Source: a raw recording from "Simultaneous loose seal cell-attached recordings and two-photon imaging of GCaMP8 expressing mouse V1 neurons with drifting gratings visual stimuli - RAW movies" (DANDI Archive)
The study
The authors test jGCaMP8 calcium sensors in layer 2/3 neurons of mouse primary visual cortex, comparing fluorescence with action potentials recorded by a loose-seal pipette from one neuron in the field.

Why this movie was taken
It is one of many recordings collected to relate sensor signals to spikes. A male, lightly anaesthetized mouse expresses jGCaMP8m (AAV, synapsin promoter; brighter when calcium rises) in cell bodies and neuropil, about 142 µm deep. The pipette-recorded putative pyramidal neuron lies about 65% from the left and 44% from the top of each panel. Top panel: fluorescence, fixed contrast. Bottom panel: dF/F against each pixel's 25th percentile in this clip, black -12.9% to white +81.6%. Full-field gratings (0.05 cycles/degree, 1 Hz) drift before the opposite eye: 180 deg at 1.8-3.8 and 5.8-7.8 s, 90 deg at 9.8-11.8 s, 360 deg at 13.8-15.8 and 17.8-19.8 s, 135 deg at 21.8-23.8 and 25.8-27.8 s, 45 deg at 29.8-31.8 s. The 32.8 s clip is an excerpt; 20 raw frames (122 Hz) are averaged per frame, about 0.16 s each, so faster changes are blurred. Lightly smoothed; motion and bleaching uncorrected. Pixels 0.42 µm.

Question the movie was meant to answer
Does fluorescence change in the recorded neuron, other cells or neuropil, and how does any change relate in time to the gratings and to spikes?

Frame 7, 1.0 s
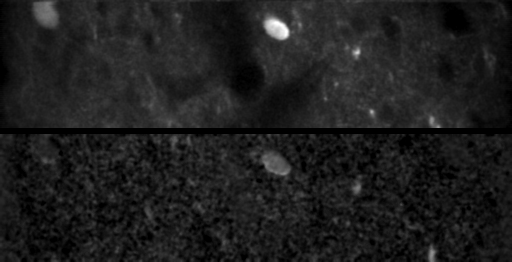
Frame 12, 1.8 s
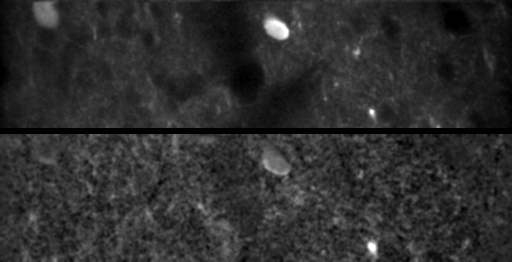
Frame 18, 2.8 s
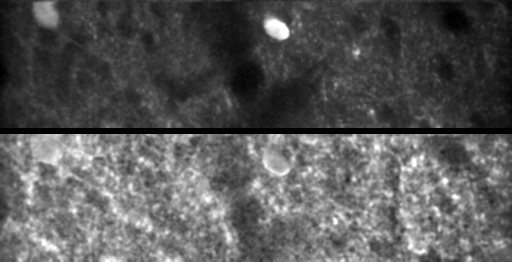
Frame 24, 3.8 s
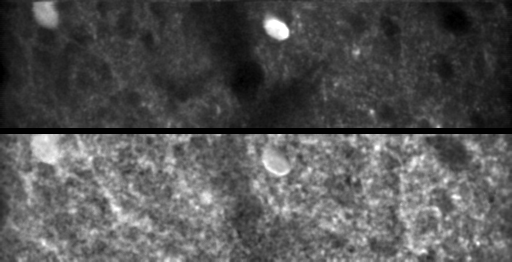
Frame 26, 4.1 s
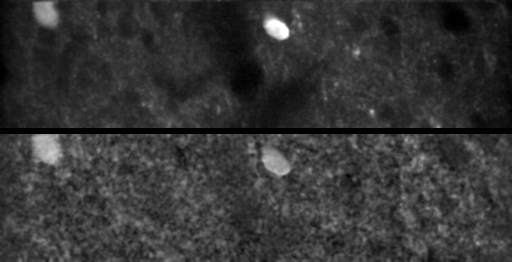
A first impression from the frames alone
One process flares in almost every gap between gratings and rarely during them, as if visual drive suppresses its cell. Seen: this process, or a near neighbour, is bright at about 0.8, 5.9, 9.3-9.8, 13.8, 16.2, 17.7, 21.0-21.5, 25.3, 29.0-29.8 and 32.8 s. Nearly all of these fall in blank periods or within 0.1 s of onset; 10.3 s is the clear exception. It stands out in raw fluorescence too. It does not stand out during the sampled 180, 360, 135 or 45 deg frames. The notes call these flares spontaneous and do not point out that they cluster in the gaps. Established: suppressed-by-contrast cells exist in mouse visual pathways, and some cortical neurons are suppressed by large gratings. Inference: this neurite may belong to such a cell, or to one silenced by surround inhibition. Against this, raised neuropil during gratings hides small flares, and one neurite is a small sample.

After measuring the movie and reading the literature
Fibre flashes lean towards gaps between gratings
At one spot, at least three neighbouring nerve-fibre segments flash at different times, and 8 of 29 clear flashes fell during moving gratings when about 14 were expected, a modest lean to the gaps that is also seen in the largest flashes elsewhere in this recording and does not show that one cell is being silenced.

Two tests needed to decide this cannot be run here: counting across the whole session (this clip is frames 13-4032 of 19,520) and at 122 Hz. Repetition in other movies was tested and came out against the finding: none of five shows a significant field-wide lean to gaps.

What is seen. The patch at the right edge is not one process. At least three neurite segments, a few micrometres apart, flash separately, with trace correlations of 0.04 to 0.35 and separate footprints. The flashes are brief and large, and movement does not explain them. They are not absent from gratings: clear ones occur at 6.89, 10.33, 27.22 and 31.49 s.

The lean to gaps nevertheless survives in weaker form. With a footprint filter and noise measured frame by frame, 8 of 29 flashes fall in gratings against 14.1 expected, p 0.015 at 0.1 or 0.2 s lag and 0.10 at zero lag. By segment, grating against gap, it is 2/7, 2/8 and 6/8, none decisive. Generic ellipses give 3 of 16 (p 0.025) in dF/F and 6 of 20 (p 0.08) in raw counts. Simpler ROI traces gave near-equal counts for B and C, but several of those weak B detections do not look like flashes.

I first attributed the lean mainly to neuropil brightening. That was too strong. Flashes of 0.25 dF/F are indeed hidden more often in gratings, but at 0.4 dF/F 0.88-0.99 remain detectable in the plain display and 0.99-1.00 after subtraction. Masking contributes but does not suffice.

The lean does not single out this site. Elsewhere in the field the largest flashes also favour gaps (30 against 50 at threshold 0.28, p 0.01; 11 against 21 at 0.35), while lower thresholds show no lean (59/64 and 104/90). This points to something shared across the field, or to threshold choice, rather than one suppressed cell.

Processing: projection is not an issue in a single plane. Averaging 20 frames blurs timing by about 0.16 s, and several flashes lie at grating onsets, so the window matters. The 32.8 s excerpt holds only eight gratings, so chance is a serious rival. The first reader's frame sheet omitted three clear grating flashes.

The source paper's passages concern somata and warn of strong neuropil signals. The nearest opened works, a review of neurite calcium signals and a study of surround suppression, do not report this timing.

Untested: mechanism, cell type and compartment. The claim reaches no further than 29 flashes in three segments of one clip.

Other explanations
1) Mainly masking by neuropil (my earlier reading, now narrowed). For: injected 0.25 dF/F flashes in the plain display pass in 0.41, 0.70 and 0.60 of grating frames (A, B, C) against 0.95-1.00 in gaps. Against: at 0.40 they pass in 0.88-0.99 against 0.99-1.00, and after differencing 0.99-1.00. Sufficient alone: about 0.15.
2) Chance, choice of window and threshold. For: results move with lag because several flashes sit at grating onsets; p 0.01-0.92 across tests. About 0.35.
3) One suppressed cell. Against: A-B correlation 0.04; C gives 6/8; every segment has at least one grating flash. Segment A or B alone could belong to such a cell (2/7, 2/8). About 0.10.
4) Movement or focus. Against: one segment at a time, no matching registration jumps. About 0.02.

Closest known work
Nearest opened: PMC6664352 (passages), review: restricted or branch-specific dendritic transients, neuropil contamination, difficulty of detecting rate reductions; no timing relative to gratings. PMC6098074 (passages): surround suppression of calcium responses by large gratings in mouse V1; reduced evoked responses, not fewer spontaneous neurite flashes. PMC10060165 (passages): same data, no neurite timing. PMC3699542 (passages): acetylcholine effects in anaesthetised rat V1, a different matter. PMC6974354 (abstract only): V1 layer 5 dendritic transients, awake. Left as new: only the unreplicated timing lean in this clip; the literature search was limited.

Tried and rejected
First filing called the gap lean mostly a masking artefact (about 0.85). The missing tests, image-level injection and footprint counts, went against that, so it is withdrawn. Its contrast figures (4-9 surround SDs in gaps, weakest 3.8; 0.4-2.7 in gratings) used single-pixel spatial SD and overstate masking for a whole footprint. Footprint templates were built from eight flashes, seven in gaps and one (5.90 s) counted as grating, so they may favour gaps; generic ellipses gave 3/13 in dF/F, and 6/14 in raw counts. Baseline suppression: median residual runs from +1% to -4% in A, +5% to -3% in B and -1% to -8% in C as the neuropil factor goes from 0.5 to 1.0, so it is not evidence either way. Single-site scan: composite site (489,59), 9/27 in gratings, p 0.035, lowest of 17 sites, compatible with selection. A check failed on a software argument. Not run: image-level injection for the field-wide counts; raw 122 Hz data and the rest of the session, which are not available here.

